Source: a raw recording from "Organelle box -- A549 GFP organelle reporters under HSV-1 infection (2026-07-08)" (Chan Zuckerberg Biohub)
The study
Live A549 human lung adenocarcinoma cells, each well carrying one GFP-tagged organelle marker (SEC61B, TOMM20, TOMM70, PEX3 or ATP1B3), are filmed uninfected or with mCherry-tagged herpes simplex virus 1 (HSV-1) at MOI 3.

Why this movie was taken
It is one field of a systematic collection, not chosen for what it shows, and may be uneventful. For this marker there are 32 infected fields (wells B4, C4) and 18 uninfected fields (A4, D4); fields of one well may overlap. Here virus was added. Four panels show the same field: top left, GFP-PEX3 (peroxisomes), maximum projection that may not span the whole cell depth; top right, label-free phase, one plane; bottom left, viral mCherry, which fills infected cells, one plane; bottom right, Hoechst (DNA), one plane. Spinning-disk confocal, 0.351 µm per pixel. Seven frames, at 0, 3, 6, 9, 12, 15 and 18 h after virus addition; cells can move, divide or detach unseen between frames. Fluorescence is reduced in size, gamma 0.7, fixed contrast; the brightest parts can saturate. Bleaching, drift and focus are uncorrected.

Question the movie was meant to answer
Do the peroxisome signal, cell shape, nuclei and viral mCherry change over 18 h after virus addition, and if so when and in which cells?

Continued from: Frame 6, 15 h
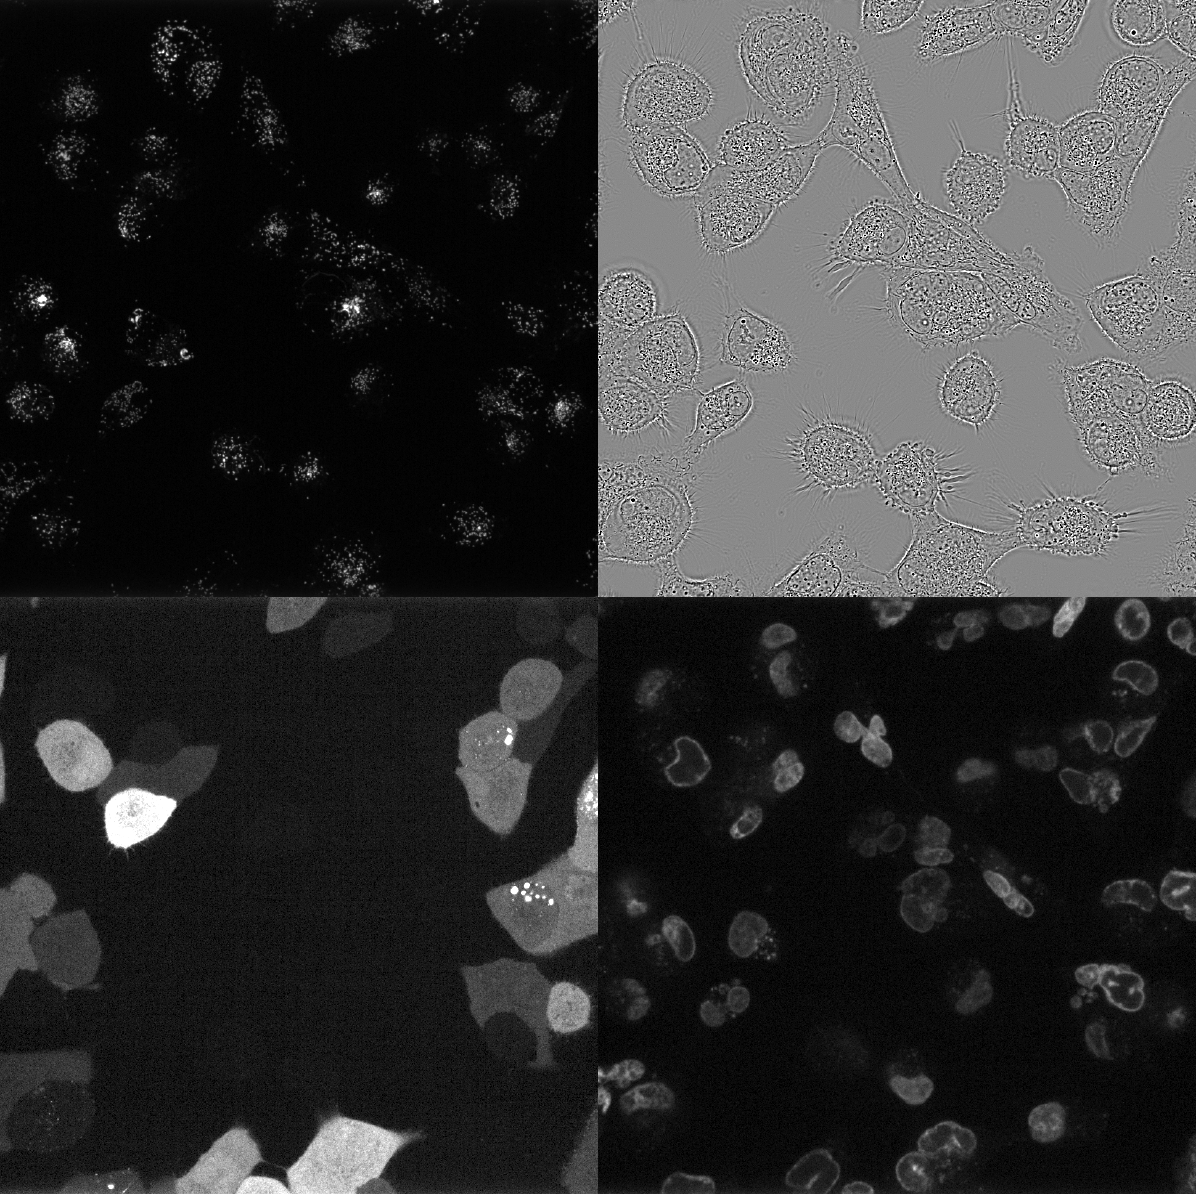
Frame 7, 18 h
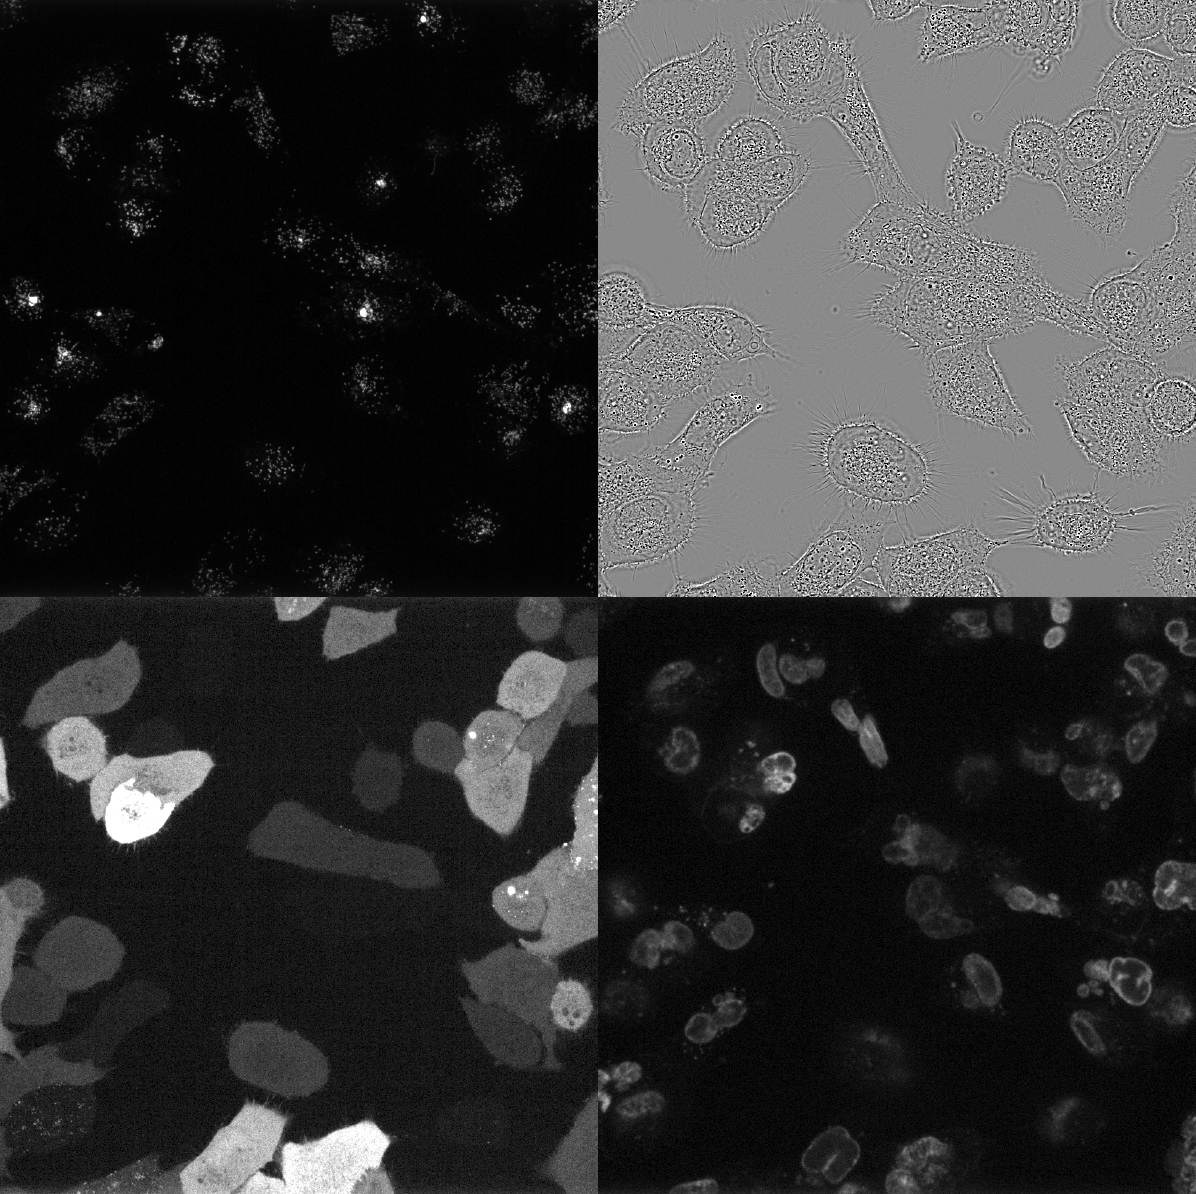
HSV-1 gene expression has reached most cells in the field. The elongated cell in the central cluster and isolated cells beside it are now mCherry-positive, while many older positives brighten further and the earliest have levelled off. Late onset or second-round spread could explain the newcomers.

The cell adjoining the brightest upper-left cell has gained about sixfold in mCherry but still differs sharply from it, so the two have not freely mixed cytoplasm. Lobed nuclei there now have Hoechst rims around dark interiors, consistent with expanding replication compartments. The rounded cell above has shrunk along with its nucleus, probably advancing toward cytopathic collapse.

Contraction is not a one-way sign of infection: the upper-left corner cell has re-spread while its mCherry rose, and a rounded cell without clear mCherry below the central cluster has flattened again. The bare fraction has stopped growing. Two lower-central cells have become one larger positive cell; fusion is possible, but so is unseen detachment and re-spreading.

Peroxisomes persist as puncta, and compact foci occur in positive cells and the still-negative central cell, so clustering is not specific to detectable infection. Across the field, however, PEX3 signal has more than halved since 0 h, whereas uninfected fields held steady or rose. This points to an infection-associated drop in detected peroxisomes, real loss or cells thickening beyond the projection, and not to bleaching alone.

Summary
A549 cells formed a spread, nearly confluent sheet at 0 h, with discrete GFP-PEX3 peroxisomes mostly beside nuclei and many nuclei already lobed, as in uninfected fields. Viral mCherry stayed at background through 6 h, as expected while HSV-1 enters, delivers its DNA to nuclei and starts transcription. By 6 h, some cells had rounded and opened gaps.

mCherry became detectable between 6 and 9 h in about five cells. It reached about seventeen at 12 h, about thirty at 15 h and most cells at 18 h. Staggered onset could reflect variable entry, host restraint or, later, secondary spread.

From 9 h, Hoechst moved into rims and septa around dark interiors in some positive nuclei. Expanding viral replication compartments, which push host chromatin outward in other studies (PMC6832731), probably cause this. Cells contracted onto retraction fibres and bare substrate rose from about 4% at 3 h to 30% at 15 h, then held as some cells re-spread. Peroxisomes stayed mainly punctate, but their total signal fell.

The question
MCherry clearly rises from 9 h, cell by cell, through 18 h. Cell shape changes from 6 h, fastest between 9 and 12 h, in positive cells and some still negative ones. Three uninfected fields closed their gaps or stayed closed over the same 18 h, and two other infected fields opened theirs, so the contraction goes with infection and not with imaging alone. Nuclei show new chromatin rims from 9 h, most convincingly in positive cells at 15 and 18 h; pre-existing lobing is not a viral effect.

Peroxisome arrangement differs between cells, with no consistent infection-linked clustering. Total PEX3 signal fell by about 56% and detectable puncta by about 45% from 0 to 18 h. The two other infected fields lost about half their signal, whereas uninfected fields held or gained, so bleaching alone does not explain it. The decline began by 6 h, before the reporter. Real loss cannot be separated from cells thickening beyond the projection. It is opposite to the rise in peroxisome number reported for HSV-1 elsewhere (PMC9366835). Per-cell tracking with full-depth stacks is needed.

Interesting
1. Some upper-right cells rounded by 6 h but became mCherry-positive only by 12 h. Early viral action on adhesion could precede the reporter, and the intact uninfected sheets favour this over imaging stress. Confidence in the order is moderate, in the mechanism low. Immediate-early protein staining (ICP4, ICP0) and UV-inactivated virus would test this.

2. Two cells without clear mCherry remodelled their peroxisomes. The large central cell went from a bar at 3 h (about 12 by 3 µm) to a rounder focus at 6 h, a short wedge at 9 h, rods at 12 h and a compact focus by 15 h. A cell left of centre developed PEX3 rings up to about 4 µm across. Shifting motor-driven transport, swelling or clustering around another organelle could do this, and infection below reporter threshold is not excluded. The changes are fairly certain; the mechanism is not. Minute-scale imaging with a centrosome marker, a second peroxisome marker and dynein inhibition would help.

3. Fine mCherry specks in an upper-right cell at 12 h were followed by bright globules, up to about 3 µm, in upper-right and right-side cells by 15 h. They could be lysosomal accumulations, engulfed debris or aggregates. Their presence is clear, their identity unknown. LysoTracker or LAMP1 imaging, z-stacks and knowing which viral construct carries mCherry would distinguish these.

